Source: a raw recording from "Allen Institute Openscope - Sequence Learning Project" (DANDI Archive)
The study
Head-fixed mice on a running wheel passively watch three 2 s natural movie clips (A, B, C: greyscale close-up footage of mice and their surroundings) while multi-plane two-photon imaging records four visual cortical areas at two depths each. Random-order sessions come before and after training sessions, in which A-B-C repeats for 50 min, then 20 min of random order.

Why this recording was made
It is one of many, not chosen for what it shows. It is 22 min into a training session (repeats 223-233 of 500; one earlier training session on record). Awake male mouse 684475, 105 days old, Cux2-CreERT2;Camk2a-tTA;Ai93(TITL-GCaMP6f); primary visual cortex (V1), 270 µm deep. GCaMP6f in upper-layer excitatory neurons brightens when a cell fires. Left: fluorescence. Right: same field as dF/F against each pixel's median in this clip, black 0% to white +53%; flickering speckle is noise. 142 frames over 59.26 s (about 0.42 s apart, each averaging 4 raw frames); pixels 1.21 µm. Clips run back to back: A starts at -1.2 s, B at 0.8, C at 2.8, A at 4.8, and so on. Recorded running speed is 0 throughout. Motion-corrected, cropped, shrunk and smoothed; bleaching uncorrected. The authors' cell segmentation failed here. Orientation may be rotated or mirrored.

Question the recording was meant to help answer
Do cortical neurons come to predict a learned sequence, and is any such prediction common to several areas?

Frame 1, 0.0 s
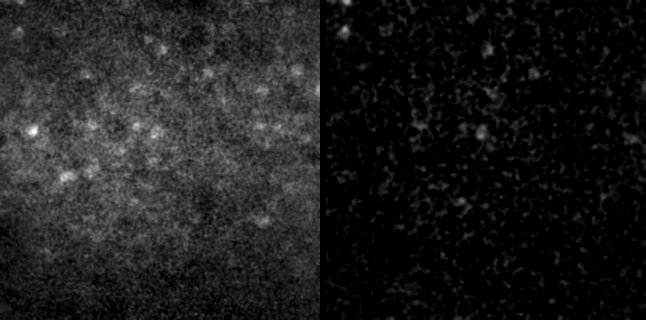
Excitatory neurons in upper V1, in deep layer 2/3 or near its border with layer 4 at this depth, are receiving clip A, now 1.2 s into its run. Visual input arrives from the thalamus largely through layer 4, while recurrent partners and feedback from higher areas add context; local inhibitory cells, unlabelled here, normally keep firing sparse. When a labelled neuron fires, calcium enters through voltage-gated channels and GCaMP6f brightens quickly, then fades over several hundred milliseconds, so each averaged frame reports recent bursts rather than single spikes.

Only a handful of cells stand above their own medians: two near one corner of the field and, more weakly, a few elsewhere, including one soma inside the close-up. The brightest cell in raw fluorescence shows almost no dF/F, so its brightness reflects a high usual level, perhaps strong expression or frequent firing, rather than a response now. The diffuse glow between somata is probably neuropil and out-of-focus cells.

The mouse is awake but still, a state in which V1 gain is typically lower than during running. With A-B-C repeating, the test is whether cells fire reliably at particular clip moments, and whether any fire ahead of their input. Repetition alone cannot separate prediction from visual drive; the random-order sessions are needed for that.

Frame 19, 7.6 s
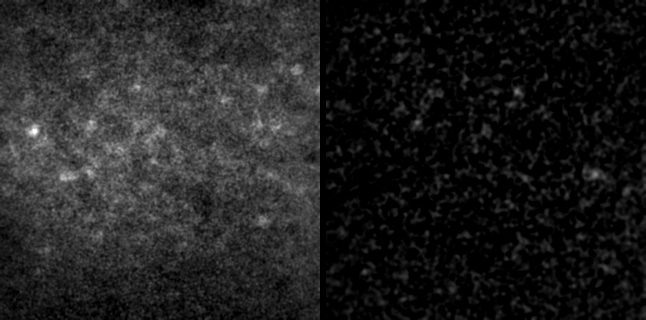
Different neurons take brief turns firing as the clips change, while most of the labelled population stays near baseline. The strongest response comes from a soma near one edge of the field. It stands about 19% above its median at 2.5 s, 0.3 s before clip C, reaches 36% around the switch and peaks near twice its median at 3.8 s, 1.0 s into C, before returning to baseline by 5.0 s. So slow a rise suggests repeated firing rather than one short burst. Because it begins before C, late-B drive or anticipation could have started it, and one pass cannot say which.

A few other somata and the diffuse signal rise together at 2.1 s, 1.3 s into B, as shared drive would do, and another cell fires late in C, at 4.6 s. Clip A returns at 4.8 s, and at 6.3 s, 1.5 s into it, a corner neuron active at 0.0 s brightens again at nearly the same clip phase. A second neuron, cut off by the opposite edge and weakly raised at 0.4 s, brightens with it. This fits stimulus-locked firing, but two passes could coincide by chance. By 7.6 s, in clip B, both have faded.

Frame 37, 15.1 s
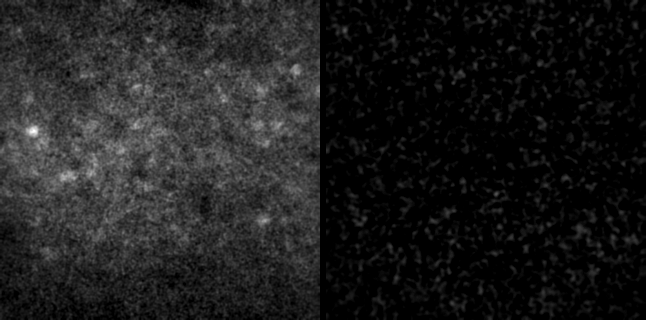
A small group of V1 neurons fires together midway through clip C, then activity passes to other cells and the population falls quiet. At 9.7 s, 0.8 s into C, about five scattered somata brighten; by 10.1 s a central one is the strongest while the rest fade, as expected if spread-out neurons share selectivity for the same clip content. That soma and a close neighbour were slightly raised at 8.8 s, but both were back in the noise at 9.2 s. The main response is therefore new firing within C, not leftover calcium, and drive by the picture is the simplest account.

At 10.9 s, just as A begins, two different cells jump out of the noise, one to the dF/F ceiling, and fade within about a second. Frame averaging leaves A onset, late-C drive and anticipation open. At 12.2 s, 1.4 s into A, the corner cell and its edge-cut partner are silent, so their earlier response does not repeat on this pass. In B, one soma fires at 13.4 s and another at 13.9 s, 1.1 s into the clip; the second is near baseline by 15.1 s.

The diffuse signal is about 2% above its local baseline at 8.0 and 13.9-14.3 s, as it was mid-B at 2.1 s. That suggests shared neuropil drive by the clip, though small tissue movements could do the same.

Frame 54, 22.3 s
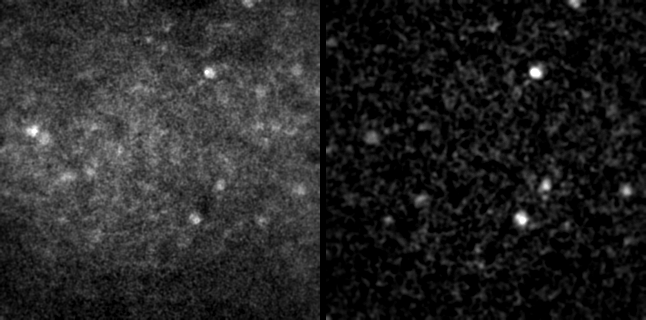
V1 excitatory neurons are firing quite differently on two passes of the same clip moment. At 16.0 s, 1.1 s into clip C, about five somata brighten, one of which also fired 0.8 s into C at 9.7 s. At 16.4 s a single central soma fires strongly, nearly alone. At 22.3 s, 1.5 s into the next C, that soma is silent while two others reach the top of the dF/F scale and about five brighten more weakly. With the picture nearly matched, the difference probably reflects fluctuating internal state, eye position or recurrent input, and low reliability of sparse upper-layer cells.

Between these passes the population is almost silent through A. At 18.1-18.5 s the corner cell and its edge-cut partner again fail to respond, which weakens the earlier case for locking. B then brings a broad, weak group at 20.2-20.6 s, with one strong soma and a diffuse rise of nearly 3%. The diffuse signal also rises during C, so it is not specific to mid-B.

At 21.0 s, 0.2 s into C, another soma jumps from noise to the ceiling, is stronger still at 21.4 s and is faint by 22.3 s. Nothing preceded the switch and firing continued into C, so drive by C's onset fits better than late-B drive or anticipation.

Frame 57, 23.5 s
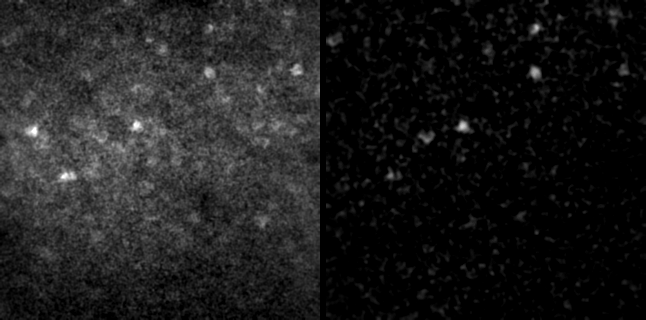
The active group in V1 hands over from late-C cells to a different set as clip A begins at 22.8 s. The two strongest late-C neurons are both still at the dF/F ceiling at 22.7 s but part ways after it. One falls by more than half by 23.1 s and is lost in the noise by 23.5 s, while the other stays strong 0.3 s into A and then halves. Since both carry the same indicator, the second probably fired more or for longer. Its signal early in A can be calcium left from C, so it does not show firing driven by A.

About four other somata are visible by 23.1 s, most of them weakly, and a central one clearly strengthens by 23.5 s, 0.7 s into A. That central soma was in the noise at 22.7 s, just before A, so a response to the new picture, or to the change itself, fits better than anticipation, though weak early firing could be missed.

The diffuse signal also falls by 23.5 s, suggesting shared neuropil drive is waning, unless the tissue shifted slightly.

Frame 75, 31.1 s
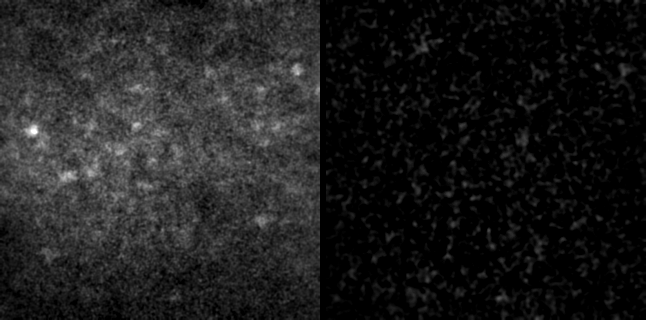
V1 neurons fire in several small episodes here, with quiet between them. One soma begins to rise at 24.4 s, 0.5 s before clip B, reaches the top of the dF/F scale by 24.8 s with a weaker partner, and is near baseline by 26.1 s. Because it was already rising within A, late-A drive is simplest and B onset alone cannot explain it; anticipation remains possible. At 31.1 s, after the next A-to-B switch, it shows no trace of a similar burst.

At 28.2-28.6 s, 1.3-1.7 s into C, a soma cut by the field edge fires strongly, with a second strong cell that is gone by 28.6 s. At 29.0 s, just as A begins, two cells jump out of the noise together: the same pair that did so at the A onset of 10.9 s. They were silent at the A onset of 16.8 s, and only one was weakly raised early in the A that began at 22.8 s. This repeat is the clearest onset-timed response so far, but fast drive by the new picture would look the same as anticipation at this frame rate.

At 30.3 s, 1.4 s into A, the central soma that strengthened in the previous A reaches the ceiling again, and a corner neuron joins it, which supports drive by A. The diffuse signal barely rises in this B.

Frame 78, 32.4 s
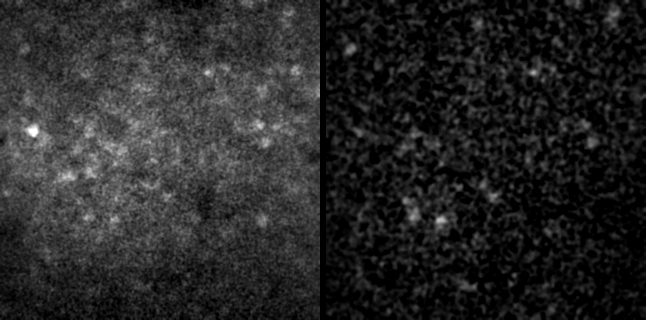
V1 excitatory neurons move from near silence to two separate bouts of firing during clip B. At 31.5 s, 0.7 s into B, almost no soma stands out. By 31.9 s two widely separated cells fire strongly, and both have largely faded by 32.4 s, as expected when a short burst's calcium is cleared. One is the brightest cell in raw fluorescence, so its high usual level does not prevent a further rise: it can still report extra firing.

At 32.4 s, 1.6 s into B, about six to eight other scattered somata brighten more weakly, the clearest being a loose local group. One of these was faintly raised from 31.5 s, near the noise, so its activity may have built up gradually. C starts only at 32.8 s, so late-B drive is the simplest account, though anticipation of C cannot be excluded from one pass.

The diffuse signal rises with this second group, probably from shared neuropil input, unless the tissue shifted slightly.

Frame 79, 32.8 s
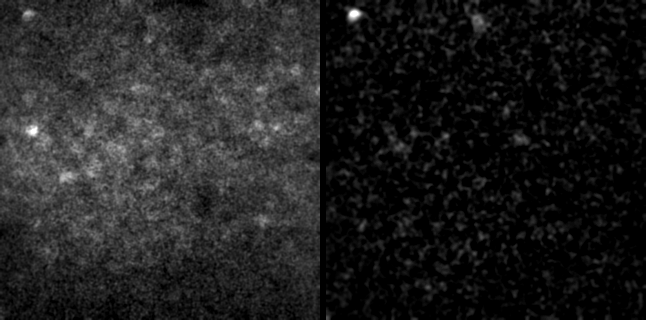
V1's late-B group drops away as clip C starts, and one different neuron near a corner of the field fires a strong burst. That soma was not distinguishable from noise at 32.4 s and reaches the top of the dF/F scale by 32.8 s, so it probably fired several spikes within about one frame. The timing coincides with the switch to C, and each frame averages about 0.4 s, so late-B drive, a rapid C-onset response and anticipation all remain possible. Whether this cell repeats at the next B-to-C switch would be more telling.

The loose local group is back in the noise in a single frame, as GCaMP6f allows when weak transients are not renewed by further firing. The diffuse signal falls with it, consistent with waning shared input, though a small axial tissue shift could dim both. One soma near the field edge stays modestly raised, so not every late-B cell falls silent together.

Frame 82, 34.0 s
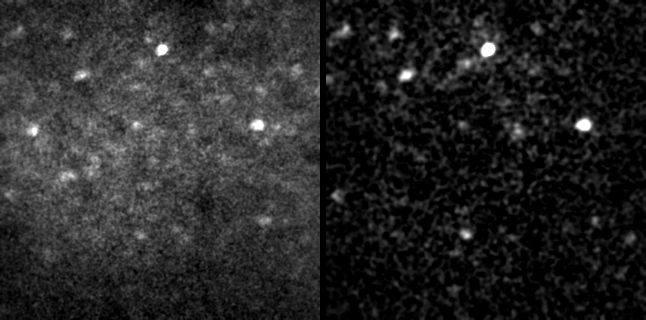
V1 neurons fire in a staggered relay through the first 1.2 s of clip C, each with its own onset and duration. The corner cell that burst as C began falls to under half by 33.2 s and is near noise by 33.6 s, as expected if its firing stopped around the switch. At 33.2 s several others are up: a central soma, the one active in recent A passes, holds its level through 33.6 s and then fades by half, while a second central cell is gone after one frame. A neuron nearer the field edge is also rising, then stays at the dF/F ceiling through 33.6 and 34.0 s. It must have kept firing well into C, so leftover B activity cannot explain it; visual drive by C is the simplest account.

By 34.0 s another cell jumps from noise to the ceiling in one frame, one more fires strongly and about seven others brighten more weakly. Such staggering fits neurons tuned to different moments of the clip, with recurrent input perhaps shaping response lengths. The central soma shows that a cell responding in A need not be exclusive to it. A learned sequence code could look similar, so this pass alone cannot show prediction.

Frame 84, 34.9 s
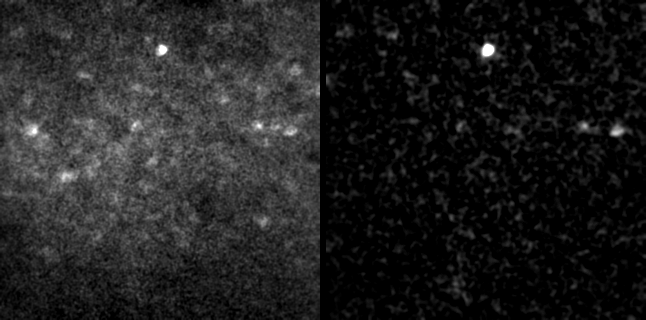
V1's late-C group dies away unevenly as the movie returns to A, leaving one neuron near the field edge still at the dF/F ceiling at 34.9 s. The other ceiling cell of 34.0 s barely weakens by 34.5 s but has lost almost half its signal by 34.9 s, while a third strong cell is already faint by 34.5 s and then lost in noise. All carry the same indicator, so the persistent neuron probably fired longer, or its transient began far above the display ceiling and is still decaying. Its signal as A begins is therefore not a response to A.

A different soma, not far from the fading ceiling cell, rises moderately at 34.9 s, having been in the noise at 34.5 s. That frame lies at the switch, so late-C drive, A onset and anticipation remain open. The same cell fired strongly at the end of A at 24.8 s, so it is not confined to one switch or one clip. The diffuse signal falls by 34.5 s, before A begins, as if shared drive wanes within C, unless the tissue shifted slightly.

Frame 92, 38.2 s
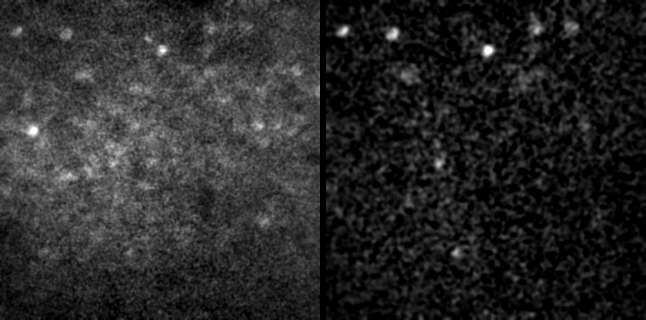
One V1 neuron near the field edge fires persistently across clip boundaries while its neighbours take brief turns. It has been raised since C and holds the dF/F ceiling through nearly all of A. It shrinks at 37.0 s and looks stronger again at 37.8 s, 1.0 s into B. GCaMP6f would lose a single burst in far less than these 4-5 s, so the slow-decay alternative at 34.9 s now looks unlikely. The cell must keep firing, probably through sustained recurrent drive or heightened excitability rather than tuning to one clip moment.

Clip A recruits its own group at 35.3 s, 0.5 s in: a central soma goes from near noise to the ceiling, about eight others brighten more weakly and the diffuse signal rises by about 3%. The central soma stays high for about a second and is in the noise by 37.0 s. It also fired in A at 23.5 and 30.3 s, so A-driven firing is well supported, although it responded in C at 33.2 s too. Two cells close to the persistent one brighten at 36.1 s and largely fade by 36.6 s.

The switch to B brings near silence, then another set fires by 37.8 s. The diffuse signal rises with it, as in earlier mid-B passes, which supports shared clip-linked drive, though tissue shift remains possible.

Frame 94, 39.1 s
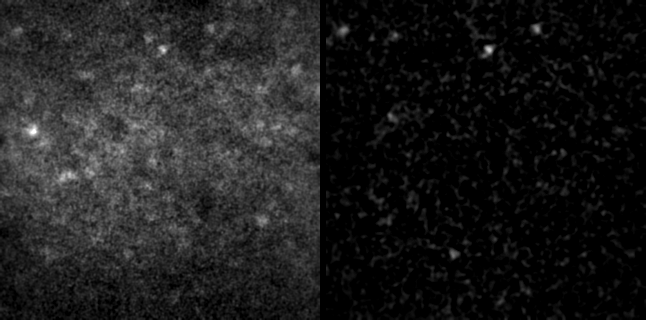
V1's late-B neurons peak at different times, then fall together as clip C begins. Of two neurons near a field corner that were strong at 38.2 s, one is almost silent by 38.7 s while the other fades more slowly. Two others, only moderately raised at 38.2 s, reach or approach the dF/F ceiling by 38.7 s, 0.1 s before C, and drop by 39.1 s. Their rise began during B and was not sustained 0.3 s into C, so late-B drive is simplest, though anticipation remains possible.

No soma near a corner jumps from noise to the ceiling at this switch, so the burst seen at the previous B-to-C switch did not repeat, which weakens a reliable onset or predictive response. The strongest cell, probably the persistent one, finally weakens by 39.1 s but has not fallen silent.

The diffuse signal falls from 38.2 s onward, probably as shared drive wanes; a small axial shift could dim both it and the somata. No new strong C response has appeared yet.

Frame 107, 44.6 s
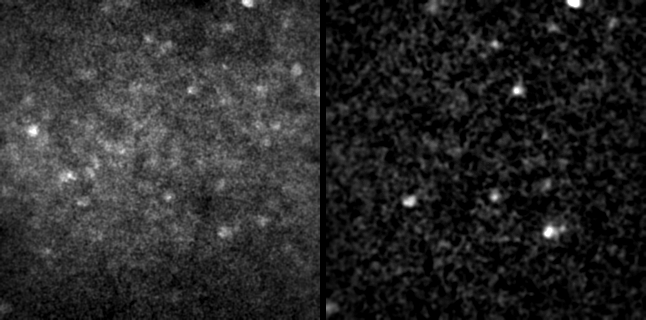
V1's response to clip C builds into one of the strongest group events so far, then activity ebbs through A and a different group takes over in B. One soma fires by 39.5 s, 0.6 s into C, and its neighbour reaches the dF/F ceiling with it by 39.9 s. By 40.3 s, 1.5 s into C, six somata are at or near the ceiling and about four more are raised. The cell that was weakening at 39.1 s, probably the persistent one, climbs back to the ceiling. It was also there at 34.0 s, 1.2 s into C, so C may help re-excite it, which tempers my earlier emphasis on drive untied to a clip moment. This time it fades through A and is lost by 43.7 s, so long persistence is not a fixed response to C.

The central A-responsive soma fires again at 41.6 s, 0.7 s into A, beside another strong cell. As B begins at 42.8 s most cells are quiet, but one soma fires steadily across the switch, at 42.9 and 43.3 s, having been weakly active in A. A soma cut by the field edge then jumps to about twice its median by 43.7 s and is still at the dF/F ceiling at 44.6 s. Others join by 44.6 s, 0.2 s before C. The diffuse signal also rises then, by about 4%, as in earlier B passes, suggesting shared drive, though tissue shift or anticipation of C cannot be excluded.

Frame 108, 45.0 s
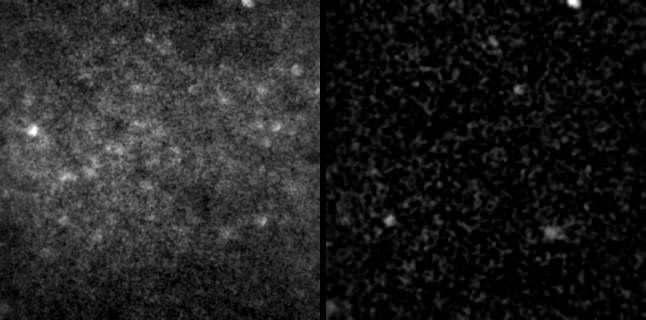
V1's late-B group shuts down as clip C begins, and the soma cut by the field edge is fading too, although it still sits close to the dF/F ceiling. Its underlying fluorescence was about twice its median at 43.7 s and is now about 56% above it, a decline the display ceiling hides. Ordinary calcium clearance after its B firing could account for that, so its signal now is not evidence of a response to C. Of the other active cells, two vanish into noise within one frame and two keep a weak signal 0.2 s into C, as expected if their bursts ended at slightly different times or differed in size.

The late-B cells and the diffuse signal have now fallen together around three successive B-to-C switches, which strengthens the case for waning clip-linked drive. The cell brightest in raw fluorescence holds steady, so a large tissue shift is unlikely, though a small one could contribute.

One soma rises moderately from noise, and it is the cell that jumped to the ceiling early in C at 21.0 s. It stayed silent at most C onsets in between, so any tie to that onset is unreliable. C onset, late-B drive and anticipation all remain possible in this frame. No cell repeats the corner burst of 32.8 s, which weakens that burst further as a reliable predictive response.

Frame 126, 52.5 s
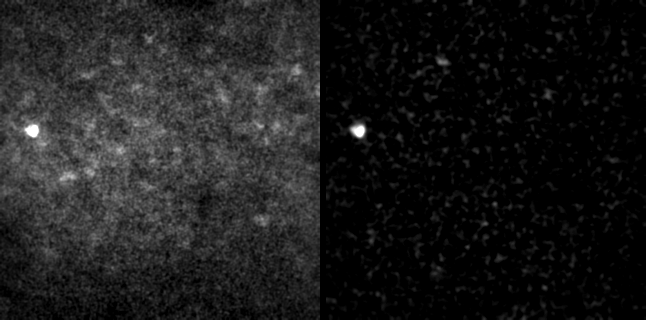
Several V1 neurons repeat responses at familiar moments of C and A, then one cell dominates from B to the end of C. The soma rising at 45.0 s peaks at 45.4 s, 0.5 s into C, so C-onset drive fits it best. The edge-cut soma decays to 18% by 45.8 s, then fires a fresh burst at 46.2 s, 1.4 s into C, as it did at 28.2-28.6 s. Another soma peaks at 46.7 s, 1.8 s into C, as at 4.6 s and more weakly at 28.6 s. These cells skipped most other passes, so they are clip-related but unreliable.

A is quiet until 48.3 s, 1.5 s in, when the cell brightest in raw fluorescence fires with about four weaker ones. Among them are the central A-responsive soma and the neuron on another edge that fired 1.5 s into A at 6.3 s. By 48.8 s nearly all have faded.

The brightest cell is back at the ceiling by 49.6 s, 0.7 s into B. It also fired 1.1 s into B at 31.9 s, but it now stays high into C, shrinks by 51.7 s and strengthens at 52.5 s. Decay alone cannot do that, so it probably fired again, through visual or recurrent drive. One other soma jumps to the ceiling at 51.7 s, 0.8 s into C. The diffuse signal rises weakly in B and more at 51.7 s, so it follows moments in C as well as B.

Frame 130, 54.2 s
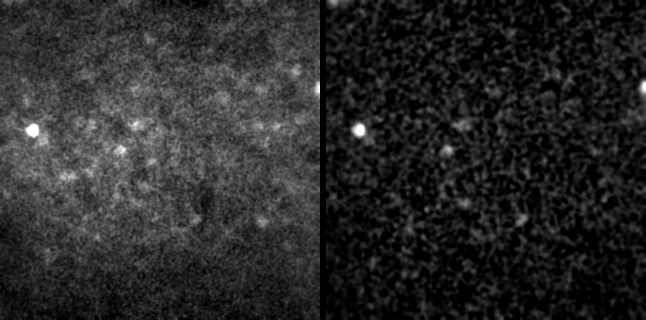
V1 falls nearly silent as clip A begins at 52.8 s, then a small group fires together 1.4 s into it. The cell brightest in raw fluorescence is still near the dF/F ceiling at 53.0 s but dims through 53.8 s, as expected if its late-C firing stopped and GCaMP6f decayed. By 54.2 s it is back at the ceiling, so it fired again. Bursts in B, C and now A suggest a bout of raised excitability or recurrent drive more than tuning to one moment.

A soma cut by the field edge, not the one active late in C, jumps from noise to the ceiling in the same frame, while about five others brighten weakly, the central A-responsive soma among them. This edge neuron also fired 1.5 s into A at 6.3 and 48.3 s and stayed weak or silent in other A passes. Late A therefore seems to drive it, but unreliably.

The diffuse signal rises too, by nearly 5%, so it is not confined to B and C. Shared neuropil input or a small tissue shift could contribute, but neither readily explains the two strong somatic jumps. B starts only at 54.8 s, so late-A drive is the simplest account.

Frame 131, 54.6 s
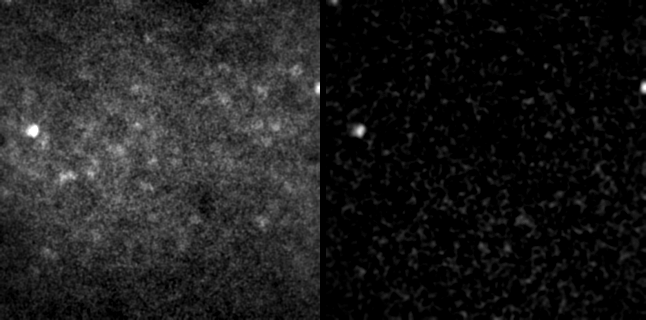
V1's late-A group loses its weaker members before clip B is due at 54.8 s, leaving two neurons strongly active. The soma cut by the field edge has lost almost nothing since the last frame, at roughly 53-58% above its median. A transient that size would normally shrink clearly in 0.4 s, so it probably kept firing. The cell brightest in raw fluorescence dims but stays well above baseline, as expected if its burst has eased and calcium is clearing. The few weakly raised somata nearby sink into noise, which needs no active suppression: small GCaMP6f transients fade this quickly when firing is not renewed.

The diffuse signal drops across most of the field, probably as shared neuropil drive wanes late in A. The drop is uneven, however, and one flank of the bright soma loses more signal than the other, so a small tissue shift may exaggerate both changes. No new strong response appears, so this moment gives no sign of neurons anticipating B.

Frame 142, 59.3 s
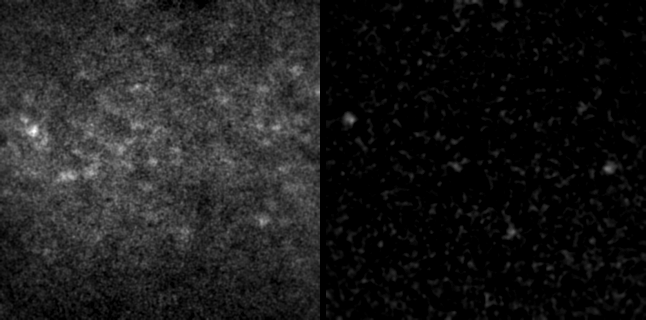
V1's two late-A cells fall quiet in B before a broad, weak group fires late in the clip, and C then drives a smaller response. By 55.5 s the edge-cut soma is lost in noise and the cell brightest in raw fluorescence is barely raised. It shows no new rise through B, which weakens its proposed B sensitivity. Its partner of 31.9 s does repeat: that soma jumps from noise to the ceiling at 55.9 s, 1.0 s into B, although it stayed silent at this moment in most other passes.

About ten scattered somata brighten at 56.3 s with the diffuse signal, another fires at 56.7 s, and nearly all have faded by 57.2 s, 0.4 s into C. Similar mid-to-late-B rises in earlier passes support clip-linked population drive, even if membership varies. One neuron, in the noise at 57.2 s, rises at 57.6 s, peaks at the ceiling at 58.0 s, 1.2 s into C, and is falling by 58.4 s, when a neighbour begins to rise and peaks at 58.8 s. Sequential C-driven firing fits better than leftover calcium.

Both are lost by 59.3 s, 0.5 s into A, when three other cells are weakly active. One, beside the brightest cell, also fired late in B, so it isn't confined to one clip moment. Nothing here isolates prediction from visual drive.

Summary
Excitatory neurons in V1 receive movie-driven thalamic input largely through layer 4, which recurrent and feedback input reshape. Spikes admit calcium, so GCaMP6f reports recent bursts; many single spikes go undetected in this mouse line (PMC8060029). In this still mouse, firing was sparse: small, changing groups took turns over a mostly quiet population, for example through C at 32.8-34.0 s. Larger groups appeared at 34.0, 39.9-40.3 and 44.6 s, and near silence at 48.8 s. Responses were partly tied to the clip. Population patterns were more alike at matched clip moments than at different ones, though weakly. A central soma fired in seven successive passes of A (23.5-54.2 s), and less often in C. Most transients faded within about a second, but a neuron near the field edge stayed active with fluctuations from about 33 s until after 42 s. An edge-cut soma fired in B at 43.7 s, decayed, then fired again at 46.2 s. The cell brightest in raw fluorescence fired repeatedly at 48.3-54.2 s. The diffuse signal was higher 0.8-1.6 s into B than at B's start in all ten passes, with a smaller rise in C.

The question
This movie does not answer it, and most repeatable activity fits visual drive. In this mouse's random-order session before training, while it ran, the diffuse signal rose at the same moment of B, even after grey or another B, so that response needs neither learning nor A before it. Three observations come closest to anticipation. Two cells jumped together as A began at 10.9 and 29.0 s, but not at most other A onsets; one of them also fired about 0.4-0.9 s into A and C in that random session. A soma began rising 0.3 s before C at 2.5 s, and a corner cell burst as C began at 32.8 s; neither repeated. Frames of 0.42 s blur such onsets. In other V1 work, ramps that look anticipatory were already present before sequence training (PMC10849505), so comparison across sessions is essential. With one plane in one area and about ten passes, the movie cannot show learning or commonality across areas.

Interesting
1. One neuron outlasted several clips (33.2-42.9 s). It was weakly raised at 0.0 and 23.1 s too. This could reflect recurrent drive or raised excitability, with C perhaps re-exciting it. Persistence is well supported; the cause is a guess. Test: measure its event durations across all repeats and during grey screen, then use targeted patch recording.

2. Cells returned to preferred clip moments but skipped many passes: late A at 6.3, 48.3 and 54.2 s, late C at 4.6, 28.6 and 46.7 s. Different cells often filled the same moment (16.4 versus 22.3 s). Gaze, arousal or adaptation might select which cells fire. The central A cell, found again in the same plane two days later, fired in four of ten A passes and not clearly in B or C, yet was inactive in the random session while the mouse ran. That is suggestive, not proof of learning. Test: model responses across 500 repeats with pupil size, gaze and repeat number.

3. The diffuse signal follows the clips, swinging by about 3% from the start to the middle of B. The rise scales with tissue brightness, unlike evenly added screen light, and lateral movement stayed under about 1 µm. Shared axonal or dendritic drive is the likely source; I am confident of the timing, less so of the origin, since axial movement was not measured. Test: check axial motion and image axons separately.

